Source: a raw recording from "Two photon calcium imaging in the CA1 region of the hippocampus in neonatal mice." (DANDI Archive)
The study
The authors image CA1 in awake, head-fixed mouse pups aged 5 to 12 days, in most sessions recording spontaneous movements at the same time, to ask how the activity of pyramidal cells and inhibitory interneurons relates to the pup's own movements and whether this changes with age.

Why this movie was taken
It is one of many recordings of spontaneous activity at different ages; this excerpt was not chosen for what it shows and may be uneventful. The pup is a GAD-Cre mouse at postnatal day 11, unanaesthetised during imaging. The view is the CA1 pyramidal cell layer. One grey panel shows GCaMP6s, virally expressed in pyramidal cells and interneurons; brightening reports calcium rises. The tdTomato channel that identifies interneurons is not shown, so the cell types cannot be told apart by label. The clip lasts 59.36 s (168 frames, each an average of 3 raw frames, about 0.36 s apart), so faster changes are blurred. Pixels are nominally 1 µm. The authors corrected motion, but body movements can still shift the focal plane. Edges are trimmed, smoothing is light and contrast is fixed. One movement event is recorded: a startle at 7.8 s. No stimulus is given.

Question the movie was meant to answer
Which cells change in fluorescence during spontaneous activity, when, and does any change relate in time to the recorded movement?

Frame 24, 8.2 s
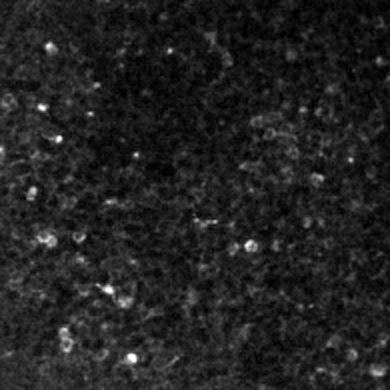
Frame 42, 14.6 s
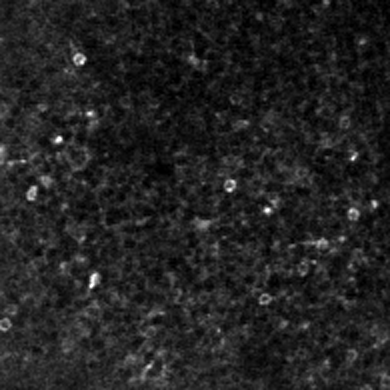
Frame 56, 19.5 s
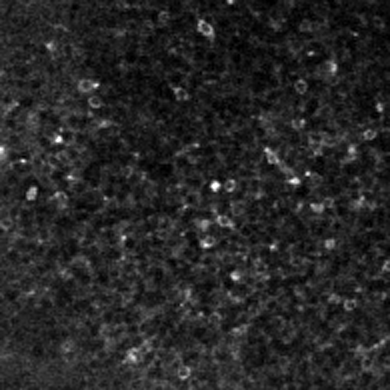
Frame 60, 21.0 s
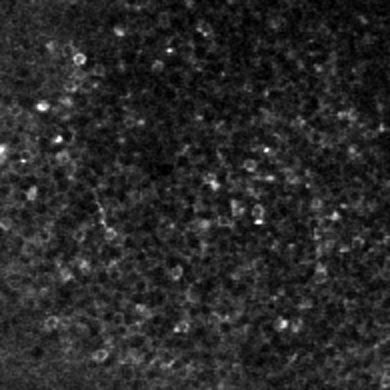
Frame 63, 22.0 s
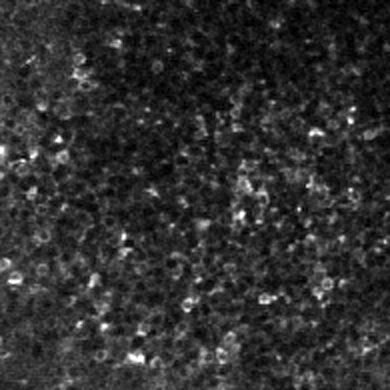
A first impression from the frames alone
A sparse, widely spaced set of cells fires together repeatedly, often as a recruitment ends. Seen: the lower-border soma brightens near 8.2, 18.5, 22.4, 32.7, 41 and 52 s. Each time, several distant sites light within about a second, though membership varies. The edge ring is lit at 8.5 to 10.0, 22.7 to 23.5, about 42 and 52 to 54 s. Most of these events fall as the population wanes, and the lower-border soma stays bright into the lulls. Inference: this may be a distributed subnetwork, perhaps interneurons with common input or mutual coupling, that helps end recruitments or escapes their end. The startle at 7.8 s coincides with only one of the six events, so movement is not required. Synchronous interneuron groups and electrical coupling are known in immature cortex, but cell type is unknown here.

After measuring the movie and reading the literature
Scattered hippocampal sites repeatedly light together before lulls
In one minute of brain imaging in one 11-day-old mouse pup, a cell and changing members of a group of 16 scattered sites (4 to 14 of them each time) lit up together six times, and fewer other sites lit up after five of the six; which cells these are, and whether they cause the lull, was not tested.

Four tests this finding needs could not be run: cell identity (no tdTomato channel), causation (no silencing), the rest of the session (this is about 4% of it), and a movement trace. What follows concerns one pup and six events.

Activity in the pyramidal layer waxes and wanes every several seconds. A filled soma at the lower border rises six times. Sixteen of 497 other sites share its rises; shifted surrogates give at most four. Partners chosen in one half of the clip follow it in the other (0.28 and 0.39 versus 0.01 and 0.04), and sixteen remain without the startle and the large 22 s burst. An unseeded decomposition recovers a set with five of the six events. Membership varies: 4 to 14 of 16 join each time and none joins all six.

Background texture is stable and no frame shifts by a pixel, so focus does not explain the brightening, though sub-pixel displacement follows the startle and is raised at 22, 32.7 and 51.9 s. Averaging three frames hides order within 0.36 s; the single plane makes branches look like separate sites; saturation clips amplitudes; and the excerpt limits the events to six. None of these would create the recurring co-activation, but the second inflates the count of 'cells': 10 of 16 sites measure 13-31 pixels. The set is therefore some cell bodies plus processes.

Onsets elsewhere fall after five of six events (circular-shift position 0.012; interval shuffle p=0.0002; four events, p=0.017). Against this, whole-field fluorescence falls after only four of six; 18.1 s has no fall and only four members; 40.5 s comes after its fall; two falls have no set event; and solitary member events show no fall. Cells still bright from a burst may also hide new onsets. In other movies co-active sets are common, but only 6 of 25 top hubs and 1 of 4 assemblies precede a fall.

I infer mainly interneurons and their processes under shared drive. Unseen movement is the chief complication: one event is at the startle, and in the P12 movie other3, 9 of 12 hub onsets lie near recorded movements, untested against chance.

The source paper already reports that at P9-12 interneuron activity is, on average, followed by a pyramidal drop, during immobility and after movement. Co-active interneuron units are known in adults, and a P11 model gives inhibition a role in silencing. What is left as new is a recurring sparse set in one pup; the full session with tdTomato would test it.

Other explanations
1. One or a few neurons seen many times, soma plus branches (25% as the main cause; partly true in any case). For: 10 of 16 are small spots, near-simultaneous. Against: event lists and amplitude profiles differ, and soma-sized sites [94,338] and [177,320] are separate cell bodies. Morphology was not traced.
2. Unannotated movements driving interneurons and suppressing pyramidal cells (about 35% for most events; overlaps with the best reading). For: 1 of 6 events is at the startle; residual shift raised at 22, 32.7 and 51.9 s; in P12 other3, 9 of 12 onsets of three hubs lie within about 1 s of recorded movements (some before it), but none at its 23.5 s startle, and this was not tested against chance; the paper admits undetected movements. Against: 5 of 6 events have no recorded movement; no shift at 18.1 and 40.5 s.
3. A pyramidal-cell assembly (15%). Against: filled soma, opposed timing. Not excluded without tdTomato.
4. Focal shift or motion artefact as the cause of the brightening (3%). Against: texture stable, only selected sites change, site-specific decays.
5. Chance overlap (<1% for the synchrony; perhaps 5-10% for the population phase, which rests on 6 events).
6. Counting bias in the phase result: cells still bright after a burst are less likely to show a new onset. Partly answered by shift nulls and by events away from bursts; not excluded.

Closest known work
Nearest: PMC9363116 (opened, passages), same dataset. Same: average interneuron activity is followed by a pyramidal drop at P9-12, with and without movement. Left as new: only that, in one pup and one minute, 16 of 497 sites form a recurring set with one soma around such drops; their being interneurons is inferred.
PMC11501041 (opened, part): adult CA1 interneurons are more correlated pairwise than pyramidal cells and form co-active units. Differs: adult, labelled, linked to pyramidal synchrony rather than to its end.
PMC9762703 (opened, passages): P3-19 CA1 pyramidal bursts in vivo; its model has inhibition promoting the active-to-silent switch. Differs: imaged Emx1+ pyramidal cells; inhibition only modelled.
PMC7486410 (opened, passages): adult early-born GABA cells recruited in synchronous events and assemblies. Differs: adult, active with the population.
Modol 2019 Neuron (assemblies of perisomatic GABAergic neurons in developing barrel cortex): seen only in the source's reference list, not opened.

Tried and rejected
Focal or motion artefact as the cause: rejected. Chance synchrony: rejected. 'Only the 22 s burst and the startle make the set': rejected. 'Any member event predicts a fall': rejected (-0.33, n=16). 'The fall after a set is general': rejected (6 of 25 top hubs, 1 of 4 assemblies elsewhere). 'All partners are distant cells': rejected, 10 of 16 are too small. The first onset detector missed the soma because saturation and slow decay inflated its noise estimate. The rise-based one at threshold 5 found 4 of its 6 events, so threshold 4 was used afterwards. A check failed; checks stopped late, and only lines printed before that are used.

